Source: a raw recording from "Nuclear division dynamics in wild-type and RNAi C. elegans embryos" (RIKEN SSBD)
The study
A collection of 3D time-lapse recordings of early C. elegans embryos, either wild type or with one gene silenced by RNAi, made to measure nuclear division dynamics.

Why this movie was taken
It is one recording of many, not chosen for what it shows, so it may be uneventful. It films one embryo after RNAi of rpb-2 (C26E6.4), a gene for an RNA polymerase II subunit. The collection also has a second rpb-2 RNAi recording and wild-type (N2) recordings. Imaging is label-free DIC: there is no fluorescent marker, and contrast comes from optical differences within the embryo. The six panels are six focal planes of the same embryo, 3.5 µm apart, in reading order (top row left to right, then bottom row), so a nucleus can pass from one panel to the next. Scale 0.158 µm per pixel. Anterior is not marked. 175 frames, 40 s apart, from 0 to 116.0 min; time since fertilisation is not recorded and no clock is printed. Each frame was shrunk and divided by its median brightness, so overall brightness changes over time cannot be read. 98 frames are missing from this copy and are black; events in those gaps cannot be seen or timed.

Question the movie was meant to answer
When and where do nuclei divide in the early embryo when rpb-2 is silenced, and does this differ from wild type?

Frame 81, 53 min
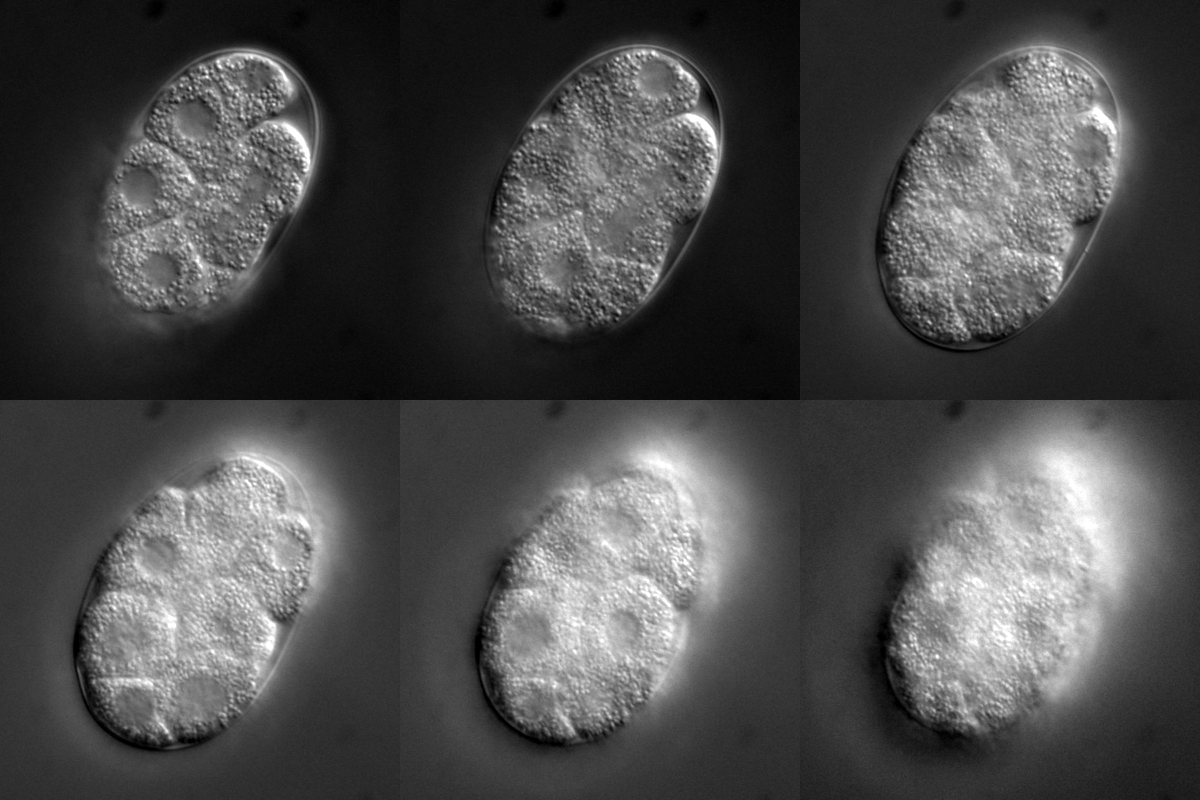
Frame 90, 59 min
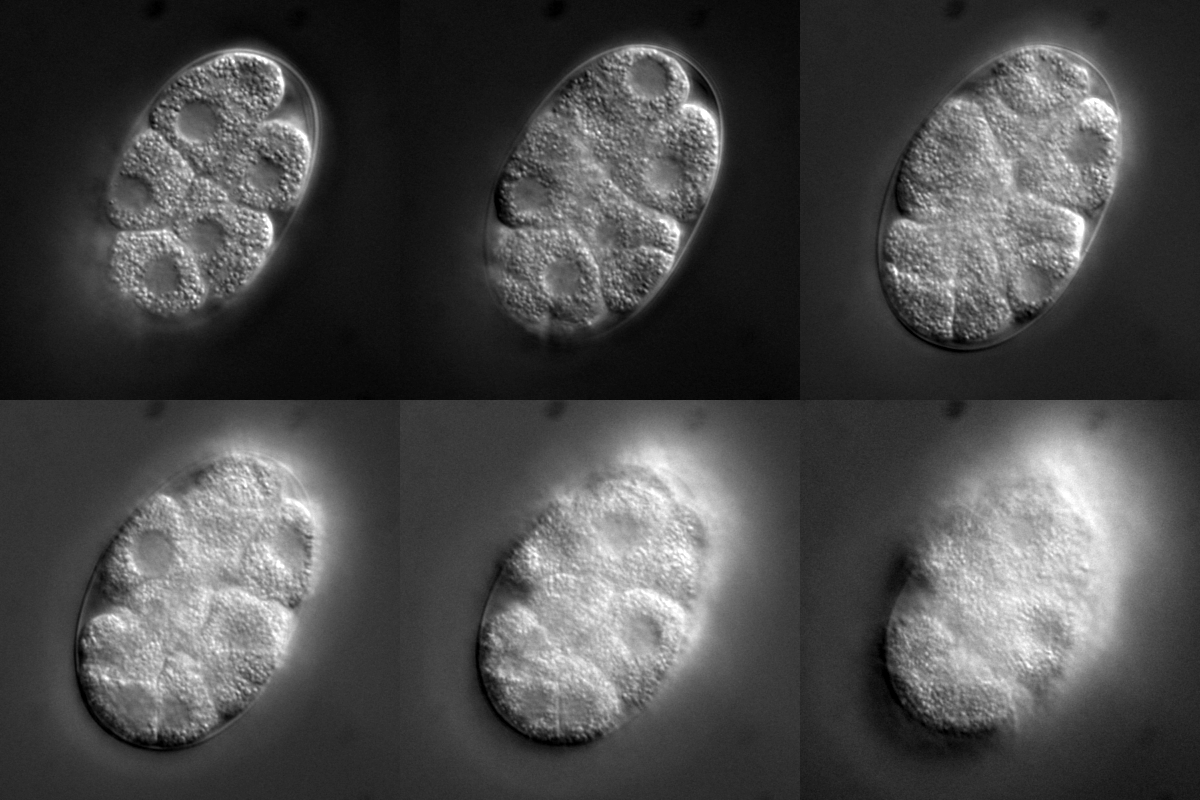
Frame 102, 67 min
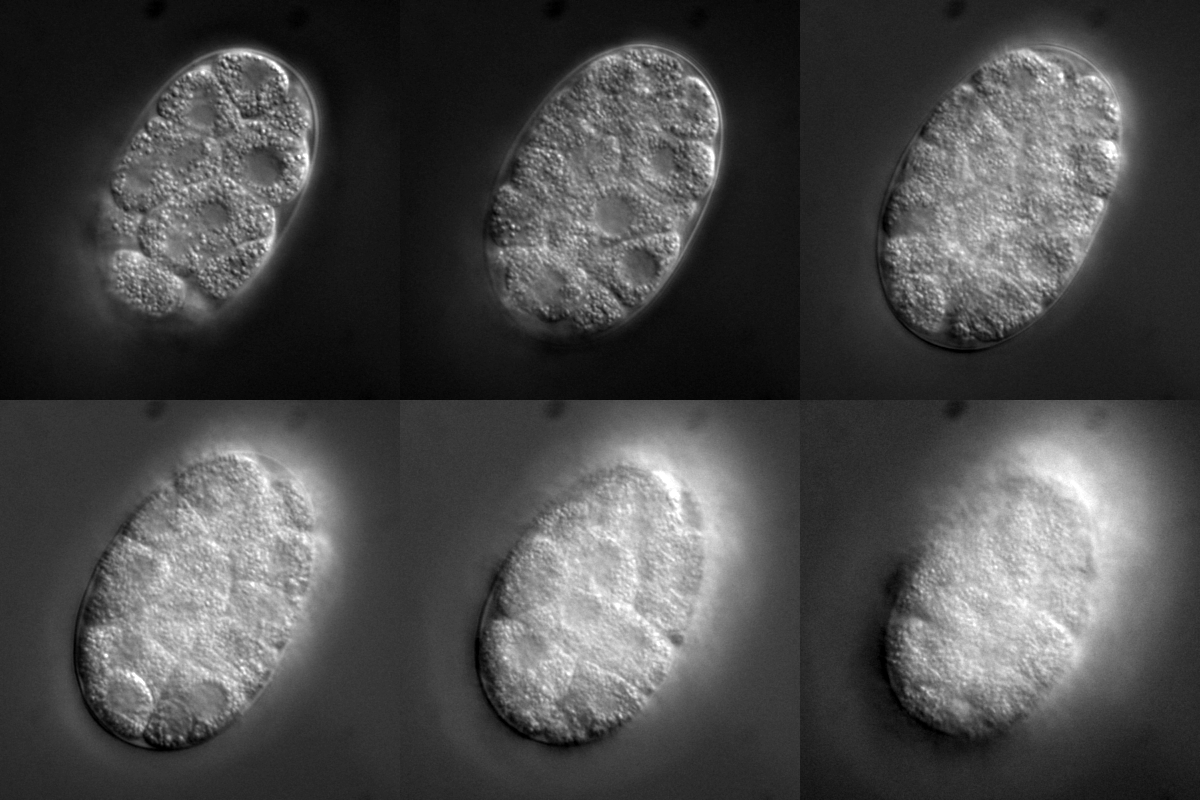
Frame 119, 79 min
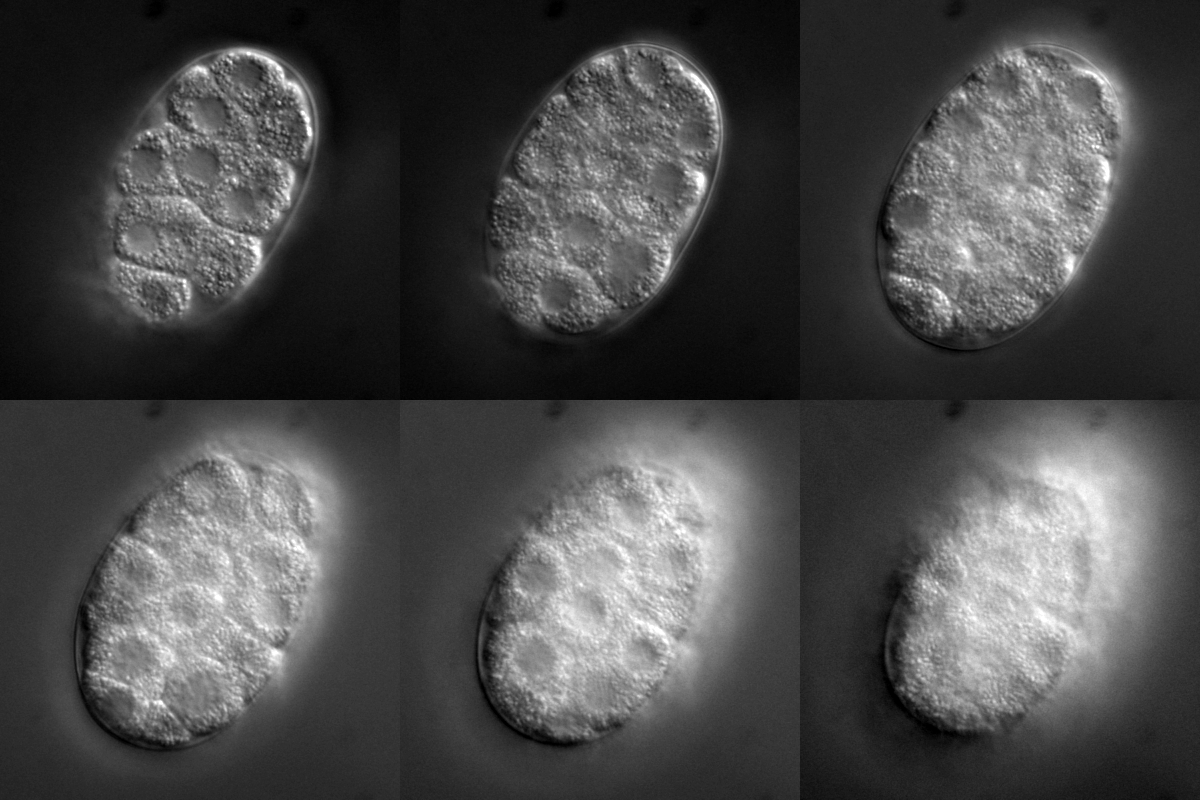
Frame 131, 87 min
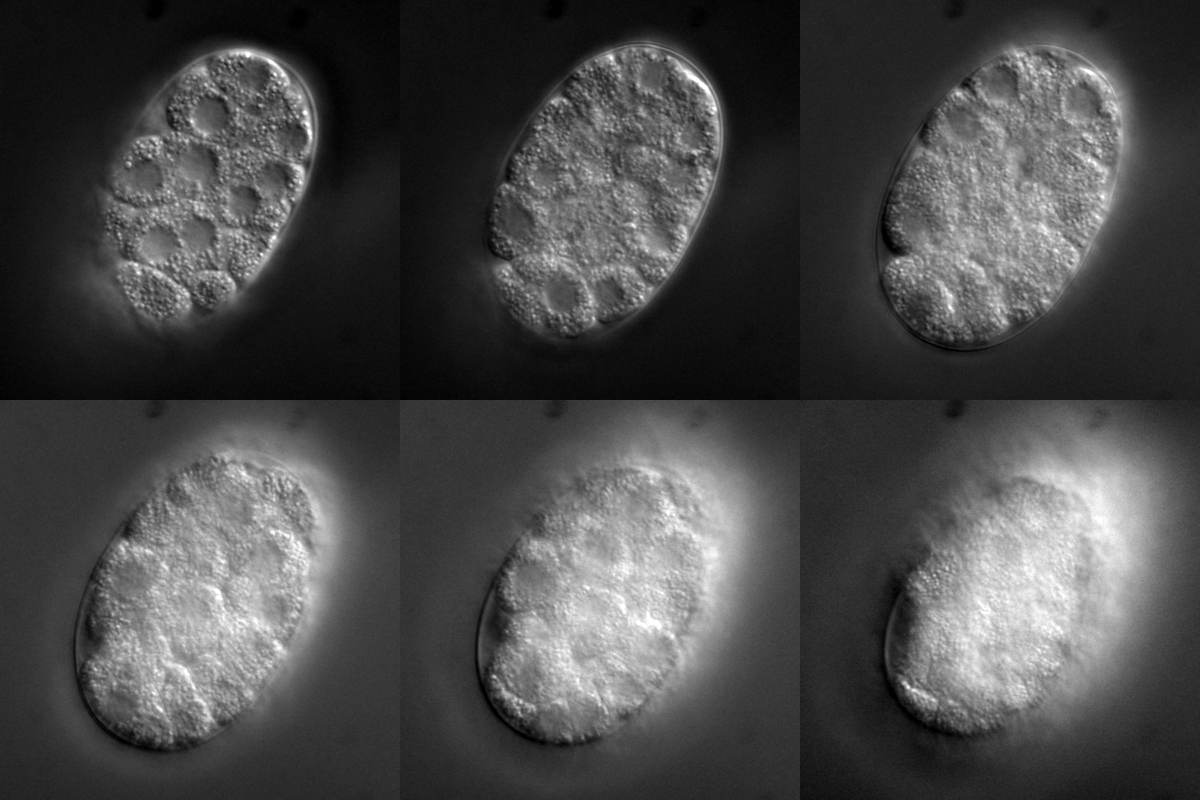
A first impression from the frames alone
E's daughters divide early, on a schedule closer to C's daughters than to MS's. Seen, with identities traced by position: E had cleaved by 55 min. Probable Ea and Ep lost their nuclei at about 80-81 min, and two nuclei lay side by side at Ea's site by 83 min, giving an interval of about 25-29 min. MS's daughters took about 18-22 min. C divided at about 56-59 min and a probable C daughter lost its nucleus at 84-87 min, roughly 25-31 min later. Established: wild-type Ea and Ep wait about 40-42 min, an extension that needs E-lineage transcription (PMC4152275). In other work E takes on C-like behaviour when the endoderm GATA genes are lost. Inference: without enough RNA polymerase II, E may fall back to a maternally set clock shared with C, rather than becoming MS-like as my notes suggested. This is the strongest candidate effect of rpb-2 RNAi here, but it comes from one embryo, with gaps and unmarked cells.

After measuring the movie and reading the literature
Gut precursor cells divide early without RNA polymerase
In 2 of 2 worm embryos treated to silence an RNA polymerase II subunit, a gut precursor cell divided about 8-15 minutes earlier than in normal embryos and while still near the surface, but its timing did not reliably match that of the C cells as first suggested.

What is missing comes first: there is no same-day control, no measure of knockdown and no reporter, so the cause is untested. The one test of the C-clock idea that could be run went against it in 1 of 2 rpb-2 embryos.

In a normal worm embryo the intestinal founder E divides into Ea and Ep, which wait about 40 minutes and sink inside before dividing; MS's daughters wait about half as long. The long wait depends on wee-1.1, a brake switched on in the E lineage (PMC4152275).

I retraced the main rpb-2 embryo from the 4-cell stage. E cleaves at 55.3-56.0 min, Ea's clear zone elongates at 78.7-80.0 and it is cleaved by 81.3: about 24-25 min. Ep's nucleus goes at 81.3-82.7, though its daughters were not followed. In the second rpb-2 embryo Ea takes about 31 min (29-33). In N2 030131_03 it takes 39-41 min, and in N2 030303_01 at least 36, a lower bound because the nucleus moves between planes. So Ea is early in 2 of 2 rpb-2 embryos and 0 of 2 N2. MSp takes about 20-23 min in the three embryos timed, which speaks against a general change of speed. 2E follows 2MS by about 3-6 and 13 min, against 21 in N2; published values are 19 in wild type and 10 in wee-1.1 mutants.

At matched times Ea lies at about 8 µm in both rpb-2 embryos and 13-15 µm in the one N2 measured. Gastrulation defects are known after ama-1(RNAi) (PMC3276164).

The C comparison does not hold as a rule. The C daughter followed takes 27-28 min (main), 25-26 (second) and 22 (one N2). Ea divides before it in the main embryo and after it in the second. Ea's duration is nearer to C than to MS in both, so the first reader's loose wording survives, but a shared clock is not supported, and slower C cycles contribute to the match.

Lost transcription-dependent lengthening is my best explanation (inference, 80%). Partial change of E towards MS is not excluded. Image processing could not make a cleavage; missing frames blur times by 1-3 min; plane changes can mimic nuclear loss, but Ea's cleavage is visible in both rpb-2 embryos.

The accessible record does not report this. A 1996 ama-1 antisense paper, which I recall but could not open, may already describe it. What is left is a replicated but small rpb-2 case of a known kind of effect.

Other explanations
1. E falls back on a clock shared with C.
For: main embryo, Ea 24-25 and C daughter 27-28, MSp about 22. Even in the second, Ea (31) is nearer to C (25-26) than to MS (21).
Against: order of Ea and C's daughter reverses between the two embryos; one C daughter per embryo only; that daughter is slower than in the one N2 timed (22), so part of the match is C slowing. About 10%.

2. E becomes partly MS-like.
For: 2E-2MS shrinks to 3-13 min. Against: Ea still takes longer than MSp in 2 of 2. Not excluded without markers. About 15%.

3. General change of speed (temperature, filming day).
Against: MSp is nearly unchanged and C's daughter is slower, opposite in sign to Ea. About 3%.

4. Misidentified cells.
Against: EMS to E to Ea traced in each embryo; the same tracing in N2 gives about 40 min, near the published 42. About 5%.

5. Processing or missing frames.
Median division and shrinking cannot create a cleavage. Missing frames widen timings by 1-3 min, less than the 8-15 min effect. A nucleus moving between the 3.5 µm planes can mimic its loss; excluded for Ea in both rpb-2 embryos by visible cleavage, not for Ep in the main embryo or Ea in N2 030303_01. About 2% for Ea.

6. Failed ingression itself changes timing.
Cannot be separated here; about 5%.

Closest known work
- PMC4152275 (opened), nearest opened. Same: shortened Ea/Ep cycle; lengthening depends on P2-induced wee-1.1; wild type 42 min and 19 min after 2MS, mutant 32 and 10. Differs: mutation of one target, not RNA polymerase II depletion, in the passages read. Left as new: the same shortening in two rpb-2 RNAi embryos, larger in one.
- PMC3276164 (opened). Same: RNA polymerase II subunit; states that ama-1(RNAi) embryos show gastrulation defects and arrest at about 120 cells, citing Powell-Coffman, Knight and Wood 1996. Differs: cell-cycle times not in the passages read.
- Powell-Coffman et al. 1996 (not opened). From memory it also reports early division of gut precursors when transcription is blocked; a lead only. If right, little is new here beyond the subunit.
- PMC3583717 (opened): mechanics of Ea/Ep internalisation; passages returned contain no polymerase experiment.
- PMC6945043 (search result only): gut-specifying gene cascade.

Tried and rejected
Measurements against or weakening my reading:
- The second rpb-2 embryo's shortening (about 8-9 min) is about half the main embryo's.
- In the second embryo Ea is still nearer to C than to MS in duration, which favours the first reader's loose wording though not a shared clock.
- Tracker elongation gave false highs on intact nuclei: 2.6 for Ea in the second rpb-2 embryo at f111, 2.2-2.4 for N2 Ep at f122-128, 2.9 for N2 030303_01 Ea at f129. It was therefore not used alone.
- Ep in the second rpb-2 embryo had weak contrast throughout (0.4-0.6) as it lay between planes.
- Ea in N2 030303_01: loss from plane 3 first read as division; plane 4 shows a nucleus there, so it is now a lower bound.

Rejected: a shared E/C clock as a general rule. Not done: MS, C and depth in N2 030303_01, and all of N2 071220_01, because no more pictures could be shown. Searches found no rpb-2 division-timing paper.

